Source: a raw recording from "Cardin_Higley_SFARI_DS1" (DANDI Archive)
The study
MeCP2 regulates gene expression; its loss causes Rett syndrome and its excess causes MECP2 duplication syndrome. Widefield calcium imaging of neocortex in awake, head-fixed mice was collected to compare large-scale activity in control, MeCP2 knock-down and overexpression animals.

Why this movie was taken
It is one excerpt of many, not chosen for its content. Male mouse 12, CRISPR MeCP2 knock-down; no stimulus listed. Dorsal neocortex, both hemispheres from above; GCaMP (470 nm excitation) brightens with pooled neural activity, each pixel pooling many cells; blood-flow corrected by the authors. Left: fluorescence. Right: dF/F against each pixel's clip mean, -3.2% (black) to +3.8% (white), smoothed. 200 frames, 0 to 59.7 s, three 10 Hz raw frames averaged per frame; every 4th line used and interpolated. Wheel speed (2 s means) is mostly 3-19 cm/s, with zero bins at 32-36, 40-44 and 56-58 s; face movement is also recorded. Midline and rear-vein changes are likely residual blood signal; mottling is noise. No motion or bleaching correction was added; scale not recorded; orientation may be rotated or mirrored.

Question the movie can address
How does the calcium signal vary over time and across the two hemispheres, and does it relate to running and face movement?

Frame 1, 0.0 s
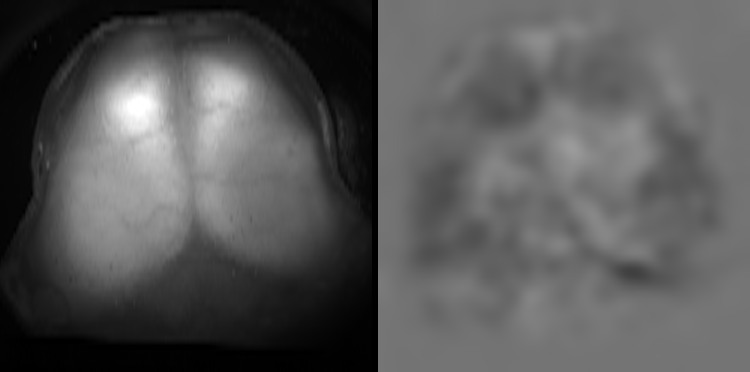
The dorsal neocortex of an awake mouse is being filmed through both hemispheres, from frontal motor areas at the narrow end to visual and retrosplenial cortex beside the rear notch. When neurons fire, calcium enters and GCaMP brightens, so each pixel pools many cell bodies, dendrites and axons. In other mice, callosal connections and shared thalamic and neuromodulatory input make the hemispheres covary, and running or facial movement, through arousal and motor-related input, raises activity across much of cortex. MeCP2 binds methylated DNA and tunes the expression of many genes. Its knock-down could alter synapses and inhibition and so this coordination, but one animal without a control cannot show that.

The cortex now sits near its clip average, with the wheel turning. Frontal cortex is slightly below its mean on both sides and the lateral margins are also low, while medial and central cortex is slightly above, so the pattern is roughly bilateral but weak. The brighter frontal patches in raw fluorescence, strongest in one hemisphere, probably reflect indicator expression or illumination, since the same areas are low in dF/F. The dark streak along one hemisphere's rear edge follows the rear vein and is probably residual blood signal.

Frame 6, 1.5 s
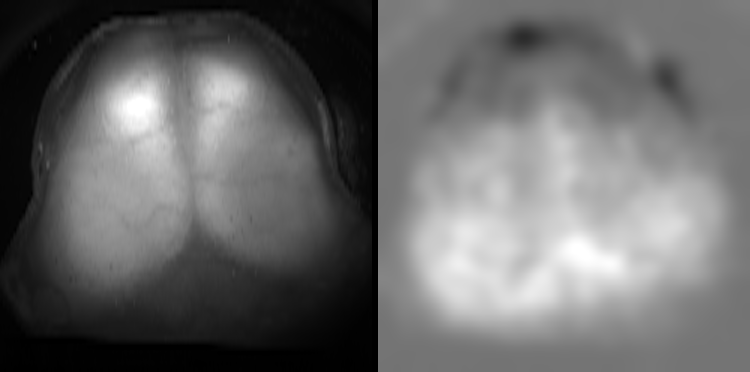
Posterior and central cortex becomes more active in both hemispheres together, over visual, retrosplenial and probably somatosensory areas, while frontal cortex stays below its mean. The rise is fast: posterior cortex is near or slightly below average at 0.9 s, begins to recover at 1.2 s and is broadly bright by 1.5 s, strongest toward the rear and sides. Such a bilateral rise suits shared thalamic or neuromodulatory drive, perhaps with visual and body feedback from running, but the wheel was already turning and its 2 s averages cannot time a trigger.

Brain movement may add to it, because paired bright and dark bands appear along the frontal and lateral margins at 1.2 s, just as frontal signal drops. The rear vein junction also swings from its darkest at 0.9 s to very bright at 1.5 s, fast for blood volume alone, so the earlier blood explanation should include possible movement. That brightest spot is therefore poor evidence of a retrosplenial focus; the broad rise on both sides is better evidence of neural activity.

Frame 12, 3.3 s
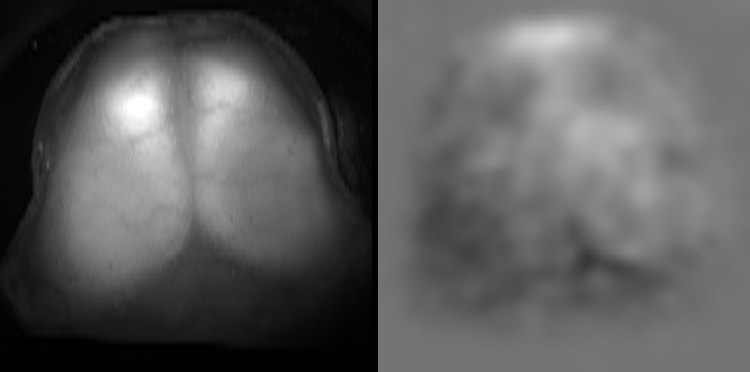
The posterior activation ends over about a second and a half, and not evenly. Visual cortex stays high in both hemispheres until about 2.1 s. In the hemisphere with the brighter raw frontal patch it is back at its mean by 3.0 s and about 1% below it by 3.3 s, while its partner keeps a rise of about 1% until 3.0 s. That partner also keeps a rise of about 2% in medial central cortex, probably motor or medial somatosensory, so the shared onset gives way to an uneven decline. This suits shared drive waning as neurons fire less and calcium is cleared, with GCaMP's own decay smoothing the fall. Since the wheel keeps turning, running alone does not hold posterior cortex high.

Meanwhile, the far frontal edge goes from dark to bright as the rear falls, and the rear vein junction turns dark between 3.0 and 3.3 s. This front-to-rear reversal could be brain tilt or residual blood signal, as could the midline band at 2.4–3.0 s, so the broad posterior rise is less secure evidence of neural activity than I suggested.

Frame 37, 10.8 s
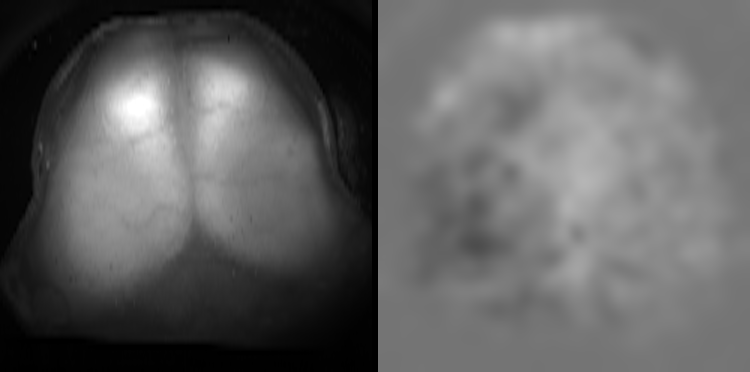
Activity moves forward, then briefly jumps back to the rear. Between 3.6 and 5.7 s frontal and central cortex is strongly active in both hemispheres, with paired bright bands over probable motor and somatosensory areas at 4.5 s. At 5.7 s frontal cortex remains 1-2% high while visual and retrosplenial areas are about 1% below their mean on both sides. Callosal, thalamic or neuromodulatory input probably couples the hemispheres, perhaps with a body movement engaging motor circuits.

The paired bands lie well inside the cortex, so the frontal brightening at 3.3 s now looks more like the start of this activation than tilt alone. The rear veins stay very dark and reach their lowest at 6.0-6.9 s, when posterior cortex is also lowest, so blood may deepen that dip.

At 7.5 s visual cortex rises about 1.5% in both hemispheres while frontal cortex stays at or slightly below its mean, much like the pattern at 1.5 s; central cortex then dips at 7.8 s. The average wheel speed has halved to 8 cm/s and face movement averages slightly higher, so a change in movement could drive this. Contrast has largely gone by 8.4 s. At 10.8 s there are only weak midline rises and a lower lateral rear in one hemisphere.

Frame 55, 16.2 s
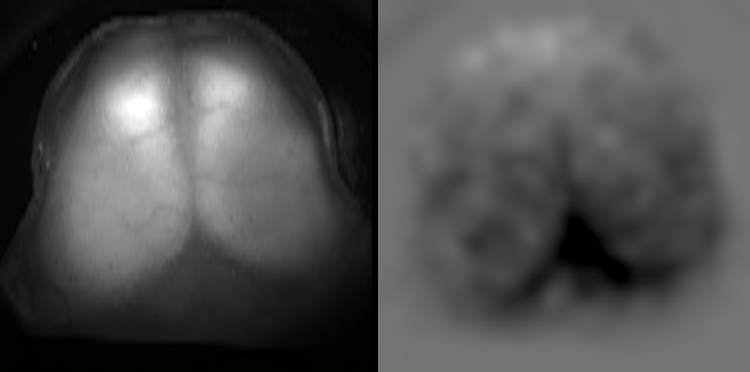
Posterior cortex stays mildly less active than frontal cortex for several seconds: from 11.7 to 13.5 s visual and retrosplenial areas sit below their mean in both hemispheres while medial frontal cortex is slightly high. Weak paired patches at 13.5 s in probable motor or medial somatosensory cortex suggest that the forward-weighted, bilateral pattern seen near 5 s partly returns. Reduced posterior drive is a plausible cause, though running continues throughout.

The larger change is probably vascular. At 15.3 s the midline and both rear venous branches brighten together, with a modest rise across cortex; by 16.2 s the venous junction is the darkest place and the posterior and lateral cortex is low on both sides. Since the whole venous outline reverses, a rapid change in venous filling, perhaps from posture or straining, now seems more plausible than I allowed at 1.5 s, though brain movement remains possible. Blood absorbs light, so the adjoining cortical drop cannot be read simply as neural silence.

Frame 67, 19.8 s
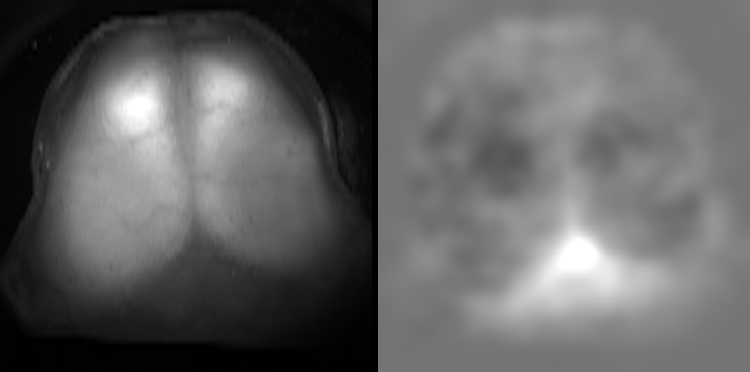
The cortex returns toward its average by 17.4 s in both hemispheres as the rear veins partly recover. That shared timing suggests that blood or movement contributed to the preceding low phase, although neural activity could have recovered too. The venous junction then stays about 2% dark through 18.6 s, turns slightly bright at 19.2 s and is at the top of the scale at 19.8 s, with both rear branches and part of the midline. The brightening spreads behind the cortical edge, so it probably reflects venous filling or brain movement rather than retrosplenial firing; after blood correction, its sign does not reveal whether the veins filled or emptied.

The far frontal edge is high while the rear is low, then fades as the rear reverses, which again allows for brain tilt. Central cortex, probably somatosensory and motor, dips in matched patches from 18.9 s and is lowest at 19.5 s, about 1.4% down in the hemisphere with the brighter raw frontal patch and 0.8% in the other. By 19.8 s the dip is already easing. Reduced local activity could produce it, but it overlaps the venous reversal. The wheel is still turning.

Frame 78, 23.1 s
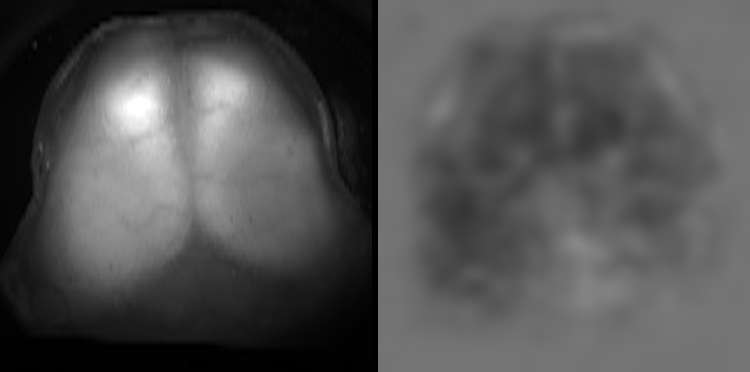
Posterior cortex becomes strongly active in both hemispheres, outlasts in one, and then much of the dorsal cortex falls below its mean. At 20.7 s visual and retrosplenial cortex rises together on both sides, by about 3% in each visual area. The hemisphere with the brighter raw frontal patch loses this by 21.3 s, whereas its partner is still 2.3% high and fades over the next half second. The shared onset suggests common thalamic or arousal drive, and the uneven decay could reflect lateralised visual or movement-related input. The rear venous junction was already at the top of the scale before this rise and stays there until 21.6 s, so blood may add to the amplitude. The average wheel speed has fallen from 13 to 3 cm/s, so the mouse probably slowed or paused, and the burst could belong to that change in gait.

The central dip of 19.5 s weakens by 21.0 s and then reappears mainly in one hemisphere.

By 22.5 s both hemispheres are near average; at 23.1 s frontal, central and lateral cortex drops about 1% on both sides. Unlike at 16.2 s, the venous junction is not dark, making shared loss of neural drive more plausible, although bright frontal margins still suggest movement.

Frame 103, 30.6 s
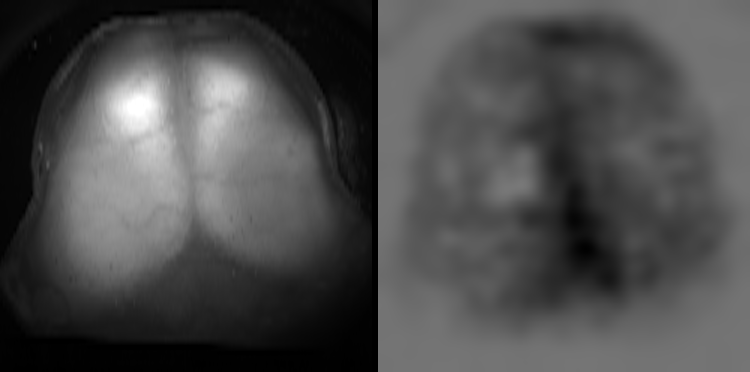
Central cortex, probably limb somatosensory and motor areas, repeatedly drops in both hemispheres at once. Matched low patches of about 1.6% appear at 25.2-25.8 s, broader in the hemisphere with the dimmer frontal patch. A deeper pair builds from 28.2 s and reaches almost 3% below the mean on both sides at 29.1 s; by 29.7 s it has recovered to about 1% below. Between them, around 27.6 s, central cortex is close to its mean. These two dips fall in slow stretches of running, averaging 7 and 5 cm/s, and face movement is also lower around the second. Brief slowing or pausing, with less motor drive and limb feedback, is therefore a plausible cause, though 2 s averages cannot show the steps.

Both dips accompany a bright rear venous junction, as at 19.5 s. By 30.6 s the junction and midline turn very dark, and a central patch in one hemisphere recovers to near its mean, while most of the cortex stays low. The bright central bands at 4.5 s also coincided with a dark junction, so opposite sign does not make central changes independent of blood. One body movement might both engage central circuits and shift venous filling. The wheel has not yet recorded a stop.

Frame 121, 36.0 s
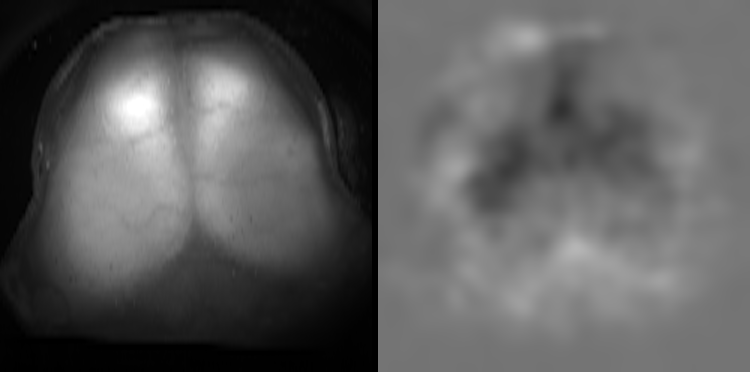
Central cortex, probably limb somatosensory and motor areas, drops sharply in both hemispheres as the mouse stops running. The wheel reads zero from 32 s; the whole cortex is low at 32.1-32.4 s, and by 33.3 s two matched patches are about 3% below the mean, reaching the bottom of the scale at 33.6-33.9 s. Stopping should remove motor commands and limb feedback, and because most of the clip is running, "below mean" here largely means below the running level. The patches have the same layout and almost the same depth as the brief dip at 29.1 s, but now last more than three seconds. That likeness strengthens the idea that the earlier dip was a short slowing hidden by the wheel averages.

The other areas recover first. Visual, retrosplenial and lateral cortex reach or exceed their mean by 36.0 s while the central patches, one hemisphere's more strongly, only fade. This partial recovery begins before the recorded stop ends, so wheel motion is not its only driver. Face movement averages well below its running level throughout the stop, so sustained grooming or whisking is unlikely; a rise in arousal before the next run remains possible.

The rear veins turn from dark to bright near the stop and stay mildly bright, so blood still contaminates the signal, but the patches lie well away from them.

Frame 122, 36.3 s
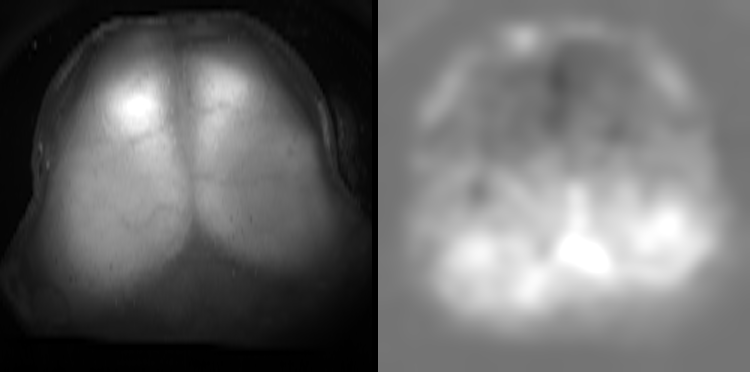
Posterior and central cortex becomes active in both hemispheres within a single 0.3 s step, just as the wheel record passes from its zero bin into renewed running. Probable visual areas rise by 2.5-3% into matched bright patches well lateral to the veins, which makes shared neural drive plausible. In other mice, movement onset and its accompanying arousal raise visual cortical activity through neuromodulatory and thalamic input and disinhibition. The 2 s wheel averages cannot show whether this rise leads or follows the first step, and a face movement could also trigger it.

Central somatosensory and motor cortex climbs in the same step by 1.5-2%, from about 1% below its mean to 0.5-0.8% above. It looks dimmer than visual cortex largely because it starts lower after the stop. Only a small low remnant persists in the hemisphere with the brighter raw frontal patch. Medial frontal cortex hardly changes, so the restart does not activate all areas equally.

The pattern resembles the posterior rise at 1.5 s. As then, the very bright venous junction suggests that blood adds to it, and bright frontal margins suggest brain movement. In mouse visual cortex, even calcium-insensitive GFP brightens by about 1% at running onset (PMC12119086).

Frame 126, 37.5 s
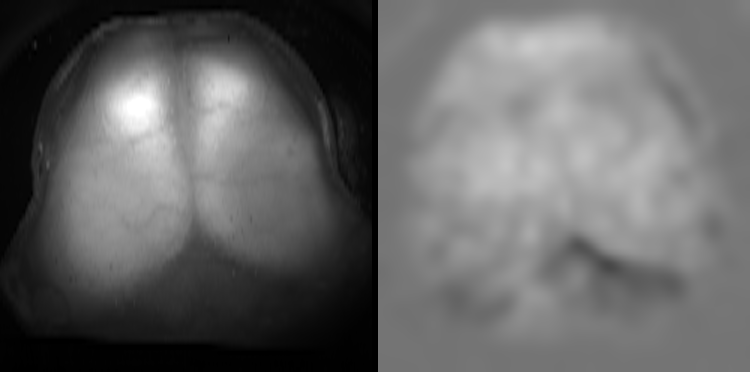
Activity shifts forward as running resumes: central somatosensory and motor cortex, already about 1% above its mean at 36.6 s, reaches 1.9% and 1.4% in the two hemispheres by 37.5 s, and frontal cortex rises to about 1%. The small low remnant in one hemisphere is gone by 36.9 s. Returning limb feedback and motor commands could sustain this, though the wheel averages cannot order them.

The posterior burst is brief. Visual cortex stays very bright at 36.6 s, loses about 40% of its excess by 36.9 s and most of it by 37.5 s, when it is still slightly above its mean except along the rear. Waning arousal drive could produce this, since the fall is within the range of reported half-decay times for cortical GCaMP6 signals, about 0.14 to 0.5 s on average (PMC4177405). The venous junction behaves differently: it drops from the top of the scale to 1% or less in the same step as that first loss, then darkens along one rear edge, while that hemisphere's frontal margin flips from bright to dark. Blood or brain movement therefore probably inflated the part of the activation nearest the veins, and perhaps some of the lateral part.

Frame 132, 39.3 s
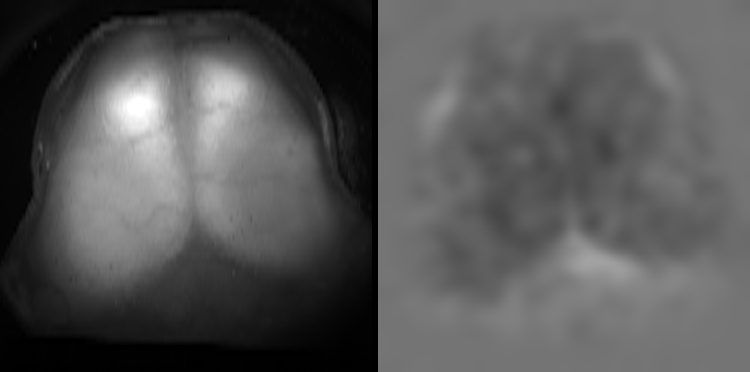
The renewed cortical activation fades quickly, and by 39.3 s most of the dorsal cortex is below its mean in both hemispheres, before the wheel's next zero bin at 40 s. The frontal and central excess is largely lost by 37.8 s. Cortex then hovers near its mean, with weak paired patches in probable somatosensory cortex at 38.7 s, and falls broadly by 0.5-1% over the next 0.6 s. Average wheel speed drops from 12 to 5 cm/s over this stretch, so arousal and motor-related drive probably wane as the mouse slows, although the average could also hide an early stop. Unlike the deep dip at 33.3 s, the fall is not concentrated in central limb areas, which suggests a widely shared input.

The rear veins stay dark until 38.7 s, then the junction turns bright by 39.3 s along with the frontolateral margins, so blood or movement could deepen the fall. Yet a much brighter junction accompanied high posterior cortex at 36.3 s, so the venous signal alone does not set the cortical level.

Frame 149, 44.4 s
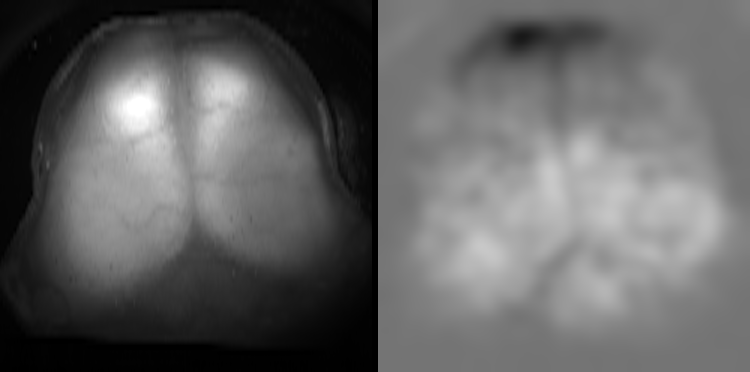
Central cortex, probably limb somatosensory and motor areas, drops in both hemispheres during the second stop, repeating the response to the first. The fall is already clear at 39.6 s as the mouse slows, and by 41.1 s matched patches about 2.5% below the mean nearly merge across the midline, consistent with loss of motor commands and limb feedback. Central cortex jumps back to about 0.7% below its mean at 41.7 s, with visual cortex just above, then falls again by 43.5 s, all while the wheel reads zero. Face movement averages its lowest of the clip at 40-42 s, so a long bout of grooming is unlikely, but a brief twitch or arousal could cause that recovery.

As the recorded stop ends, recovery is widespread. In the first 0.3 s step, to 44.1 s, central cortex gains about 1.6%, more than visual cortex, and frontal cortex about 1%. By 44.4 s central cortex is 0.9% above its mean, visual and retrosplenial cortex 1.5-2% above, and frontal cortex at its mean. Visual cortex is higher because it fell less, so the rear does not clearly lead. Arousal and returning movement drive probably contribute together.

The venous junction is slightly dark during the dip, so deep central dips do not require a bright junction. The very dark frontal edge and anterior midline still suggest blood or brain movement.

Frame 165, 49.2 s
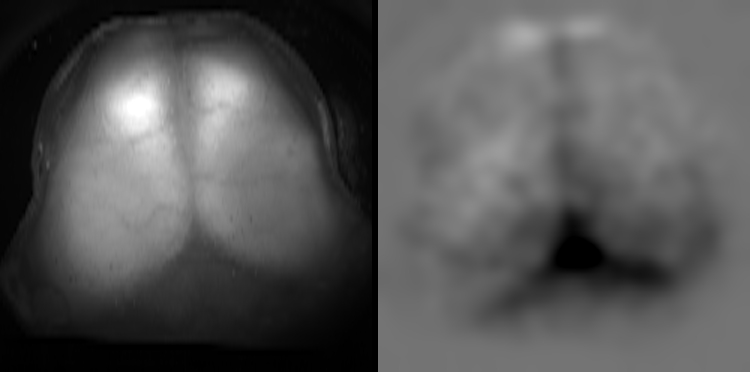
Running restarts, and this time cortex stays active for more than four seconds, led by central areas. By 44.7-45.3 s probable limb somatosensory and motor cortex, the areas that dipped during the stop, is 2-3% above its mean in both hemispheres, with visual cortex nearly 2% and frontal cortex about 1% high. Returning limb feedback, motor commands and arousal could together drive this. The rise partly fades by 45.9 s, most in visual and frontal cortex, then builds again. The hemisphere with the brighter raw frontal patch is stronger centrally for most of this time, clearly so at 46.8 s, and its partner comes closer by 47.7 s and matches it at 48.3 s. Frontal cortex recovers from 47.4 s and only the far frontal edge arrives late, so nearly the whole dorsal cortex is high at 48.3 s, suggesting widely shared drive on top of the central response.

By 49.2 s that excess is largely lost and posterior cortex falls about 1% below its mean, although the wheel still turns. The venous junction, dark for most of the time since 45.3 s, reaches the bottom of the scale as posterior cortex falls, so blood probably deepens that fall. Venous filling after sustained activity is possible; the last abrupt step suggests a posture change too.

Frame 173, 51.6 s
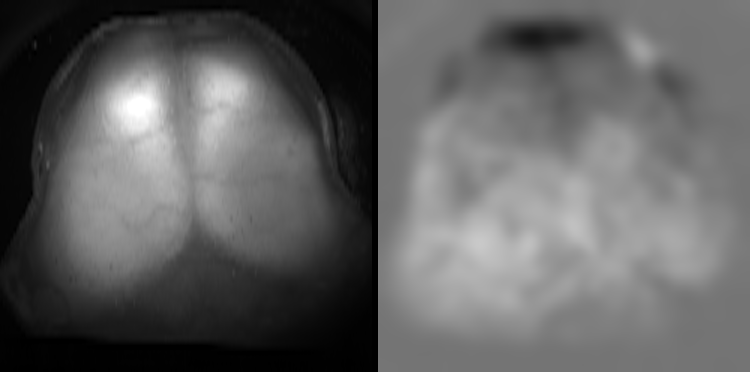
Cortex becomes active again in two phases while the mouse keeps running, so the loss at 49.2 s was a pause in activity. Central cortex, probably limb somatosensory and motor, leads: it never falls below its mean, and its patches rise to 1-1.6% by 50.1 s, stronger where the raw frontal patch is brighter. By 50.7 s a weaker rise covers most of dorsal cortex, now strongest centrally in the other hemisphere. Limb feedback and motor drive, spreading through callosal and thalamic links, could produce this. It falls to modest central patches by 51.3 s.

Activity then moves rearward within 0.3 s. Visual cortex gains 1.5-2% on both sides and retrosplenial cortex brightens too, central cortex gains little, and frontal cortex dips slightly. The layout resembles the burst at 1.5 s more than the restart at 36.3 s and comes mid-run, so it needs no restart; a face movement or brief arousal is plausible. Caution is needed near the veins, because the junction swings by more than 4%, from very dark to brighter than its mean, in the same step. The far frontal edge also turns very dark, so brain tilt or blood probably exaggerates the front-to-rear contrast. The lateral visual rise is the safer neural sign.

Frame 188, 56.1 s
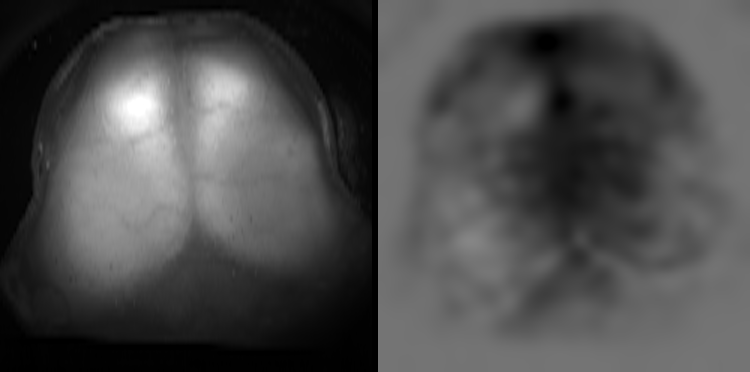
Visual cortex becomes strongly but unevenly active twice, with a central rise between, and then central and medial cortex falls as the third recorded stop begins. At 51.9-52.2 s the activation that moved rearward concentrates in the probable visual area of the hemisphere with the brighter raw frontal patch, more than 3% above its mean against about 1.3% opposite. It lies far from the veins, making local neural drive plausible. The dimmer-patch hemisphere was stronger at 21.0 and 36.6 s, so neither side consistently dominates.

The focus halves by 52.5 s. At 53.7-54.0 s central cortex rises about 2% on both sides, consistent with continued running, and the medial rear is bright at 54.3-54.6 s, next to the midline vein. Most of this excess is gone by 55.2 s as average wheel speed falls from 13 to 6 cm/s. Visual cortex then fires up again at 55.5-55.8 s, about 2.5% and 1.5%, with the same uneven layout as at 51.9 s.

By 56.1 s central and medial frontal cortex is very low on both sides, while lateral visual cortex is only falling back from that second burst. The central drop fits lost motor drive and limb feedback, as at earlier stops. It is deepest along the midline, however, and fine vessel-like streaks appear, so blood or brain movement probably deepens it.

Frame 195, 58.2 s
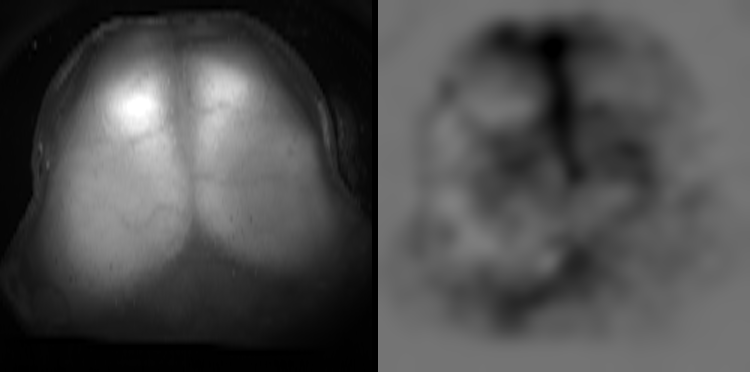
Central cortex, probably limb somatosensory and motor areas, stays low through the third recorded stop, then begins to recover unevenly as the stop ends. The broad medial drop resolves by 56.7 s into paired patches about 2.5% low on either side of the midline, as at the earlier stops. This strengthens the case for lost limb feedback and motor drive. Once its last burst has decayed, visual cortex also falls, to about 1.2-1.5% below its mean from 56.4 s, so a shared loss of arousal drive probably adds to the deeper central loss. Face movement averages well below its running level, in keeping with a quieter state.

Partial recovery precedes any recorded running. By 58.2 s posterior cortex has regained about 1% in the hemisphere with the brighter raw frontal patch, so that it is close to its mean, and about 0.5% in the other. Central patches regain 0.5-1% but remain about 1.6% low. The rear therefore looks ahead mainly because it fell less. Returning movement or arousal could drive this, but the wheel averages cannot order them.

The anterior midline stays very dark and narrows to a vein-like streak while adjoining cortex recovers, so it is probably residual blood signal or brain movement.

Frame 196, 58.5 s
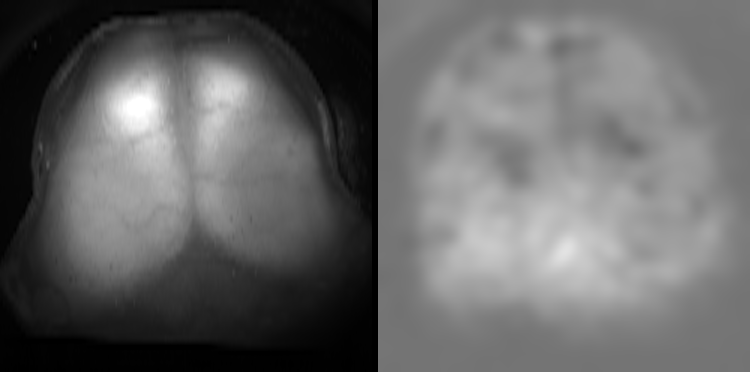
Most of the dorsal cortex becomes active in both hemispheres within 0.3 s, just after the third zero bin gives way to renewed running. The hemisphere with the brighter raw frontal patch no longer leads alone, because its partner now joins. The gain is widespread: visual, central and medial frontal cortex each rise by about 2%, and the midline and retrosplenial strip by about 3%. Visual cortex ends highest, at 1-2% above its mean, while central cortex, probably limb somatosensory and motor, only reaches about its mean, because it had fallen further during the stop. The appearance of a rear-first restart, as at 36.3 and 44.4 s, thus owes much to the different starting levels. A shared arousal input reaching most areas together explains the step better than visual drive arriving ahead of limb feedback, though the wheel averages cannot time the first step.

The rise is not purely neural. The dark anterior midline streak almost vanishes and the venous junction flips from dark to bright in the same step, with brightening behind the cortical edge. Such speed favours brain movement or a posture-linked venous shift over slow blood-volume change, and probably exaggerates the retrosplenial peak more than the lateral rise.

